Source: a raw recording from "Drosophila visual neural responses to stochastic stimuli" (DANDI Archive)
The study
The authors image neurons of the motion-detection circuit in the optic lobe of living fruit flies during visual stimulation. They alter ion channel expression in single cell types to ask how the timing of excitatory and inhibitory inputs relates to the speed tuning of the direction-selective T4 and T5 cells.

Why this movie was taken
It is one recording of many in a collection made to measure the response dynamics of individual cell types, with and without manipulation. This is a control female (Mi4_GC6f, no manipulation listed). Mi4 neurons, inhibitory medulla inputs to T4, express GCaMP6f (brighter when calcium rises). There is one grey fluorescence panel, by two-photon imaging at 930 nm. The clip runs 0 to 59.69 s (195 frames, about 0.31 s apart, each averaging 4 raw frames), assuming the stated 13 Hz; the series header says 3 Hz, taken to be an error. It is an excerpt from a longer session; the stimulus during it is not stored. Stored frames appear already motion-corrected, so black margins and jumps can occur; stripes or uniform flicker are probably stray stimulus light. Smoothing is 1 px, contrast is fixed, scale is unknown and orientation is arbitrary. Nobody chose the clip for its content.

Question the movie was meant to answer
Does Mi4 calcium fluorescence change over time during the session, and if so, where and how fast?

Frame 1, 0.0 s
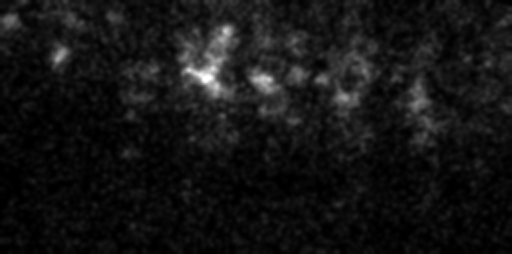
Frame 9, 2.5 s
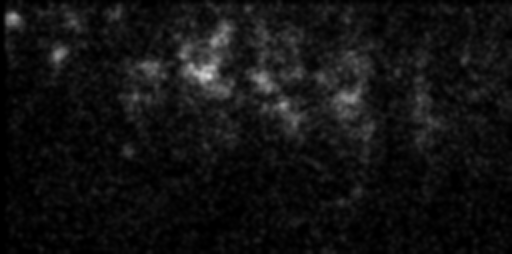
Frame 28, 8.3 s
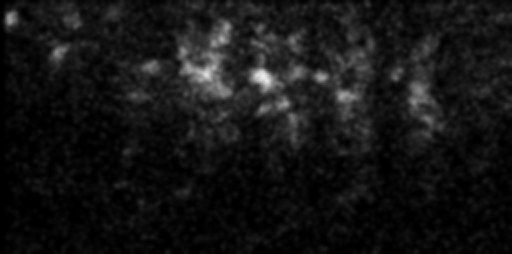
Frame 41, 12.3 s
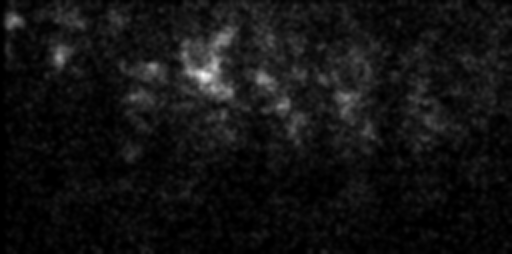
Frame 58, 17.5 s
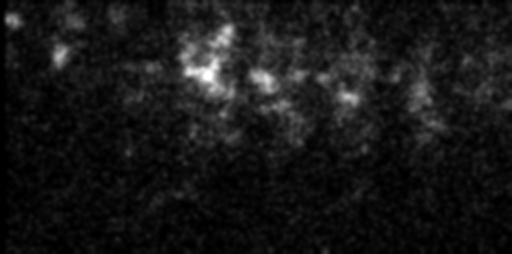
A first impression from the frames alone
Neighbouring columns share a five-second high, five-second low cycle that the brightest process largely lacks. The band rises near 7.4, 17.5, 27.4, 37.2, 47.7 and 58.2 s with falls between, while the fork varies irregularly and can be bright in either phase (22.2, 33.8, 47.7, 56.0 s). From other work Mi4 responds to brightening in a sustained way, so a repeating stimulus is a likely drive, but it is not recorded here. It is unexplained why one column inside the field, next to strongly modulated ones, should escape a drive shared by its neighbours. A limited stimulus edge, a saturated or spontaneously active cell, or a different layer could explain it.

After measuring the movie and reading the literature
Flicker drives most Mi4 spots, not the brightest
In one fly, bouts of a flickering stimulus about every ten seconds raised calcium in 12 of 16 bright Mi4 spots but not measurably in the brightest one, and in another fly the same schedule lowered calcium in some spots while the brightest stayed flat.

Untested first: there is no receptive-field map, stored stimulus or layer identity, so why one column differs cannot be decided here.

Mi4 neurons in this control fly show a slow calcium rhythm, about five seconds high and five low. Of 16 automatically picked bright spots, 12 rise in the high phase, none falls and 4 do not change significantly; wrong periods give 0.3 hits on average and 3 at most. The brightest spot, the fork base, changes by -0% [-13, 13], its first neighbour by +53% [31, 75]. Of the 4 unchanged spots only 2, including the fork base, are bounded within ±15%; the fork arm (+11% [-8, 29]) could respond modestly, and the fork tail and the area beneath follow the cycle. The fork is therefore not uniformly silent, nor a lone exception: lower parts of two band columns and the column to its left are also flat.

The likely drive is now identified. Stray light in dark pixels varies in bouts every 10.11 s in 6 of 6 movies, above a permutation level. Here the bouts match the high phase. That this is the stimulus schedule is a strong inference; the pattern shown is unknown.

Could the processing make this? The clip is a 60 s excerpt with five complete cycles, so small effects are missed. Averaging four raw frames, with 1 px smoothing, blurs fast flicker but cannot create a 10 s rhythm with different sizes in neighbouring spots. A single optical plane mixes neighbouring processes and haze, which could lend the fork tail its cycle. Clipping does not explain the flat fork: never-clipped fork pixels give +7% [-4, 19]. The band cycle survives fork-only registration, though motion regression shrinks it to 23-43%.

Other controls do not repeat the rise: 1 of 38 spots goes up and 11 go down. In one, 6 of 12 fall and the three brightest are flat; the other two are mostly unchanged. Flat beside modulated is thus clear in 2 of 4 controls counting this one. Of the two cac RNAi flies, one rises in 7 of 9 spots but moves strongly, and the other's falls are not reliable against wrong periods.

The most economical account, inferred at about 0.5, is a balance of centre, opposing surround and screen position. Mi4 has a described antagonistic surround (PMC12672718), and position-dependent sign changes are reported for Tm9 (PMC8371135). Flat spots are grouped in space, but spots on both sides respond, so one screen edge does not fit. A small hidden response, another layer or cell, or column differences as in Tm9 (PMC10882054) remain open.

The source paper could not be opened. What is left as new is a description only.

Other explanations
1. Fork outside the stimulated area, within the best explanation (about 0.2). For: flat spots are grouped. Against: responding spots on both sides.
2. Small hidden response under irregular fluctuation (about 0.25). For: arm CI reaches +29%, never-clipped fork pixels +19%, and the tail follows the cycle. Against: fork base CI excludes more than 13%.
3. Different layer or another labelled cell (about 0.15). Untestable here.
4. Clipping or saturated indicator (about 0.05). Against: never-clipped fork pixels also lack a significant cycle and the fork brightens at 22 s. High resting calcium is only partly excluded.
5. Movement or stray light as the source of the band cycle (below 0.05). y position differs by about 1.3 px between phases, but the effect survives fork-only registration, and dark background changes by about 1 raw unit against 23-145 in the upper band.

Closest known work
Nearest: PMC12672718 (opened, Mi4 passages): pronounced antagonistic surround and sustained step response of Mi4, replotted and modelled. Same cell type and the proposed mechanism; differs in having no column-to-column comparison under alternating flicker.
PMC8371135 (opened, passages): a few Tm9 cells fall to full-field OFF, attributed to fields outside the screen. Same kind of position-dependent sign; other cell type.
PMC10882054 (opened, passages): Tm9 responses and inputs vary between columns. Other cell type.
PMC6823504 (opened, passages): stochastic full-field flicker in fly two-photon imaging; other driver line.
PMC13211874 (opened, passages): ternary noise fields for Mi1, C2 and C3, not Mi4.
Left as new: only the description that, under this schedule, Mi4 spots within a fly range from up to flat (this fly) or flat to down (another).

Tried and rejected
Clipping. Movement. Stray-light cross-correlation as a test of whether the fork follows flicker events: band peaks near zero lag may be contamination, the fork is inconclusive. Fast variance: fork 32.3 vs 27.5 raw, n1 49.3 vs 42.3, settles nothing. Phase-randomised surrogates keep line power. Anti-phase of the lower first neighbour: seen in the sine fit, not significant by cycle. In a check the first number printed for fork pixels was wrongly scaled and is not used.

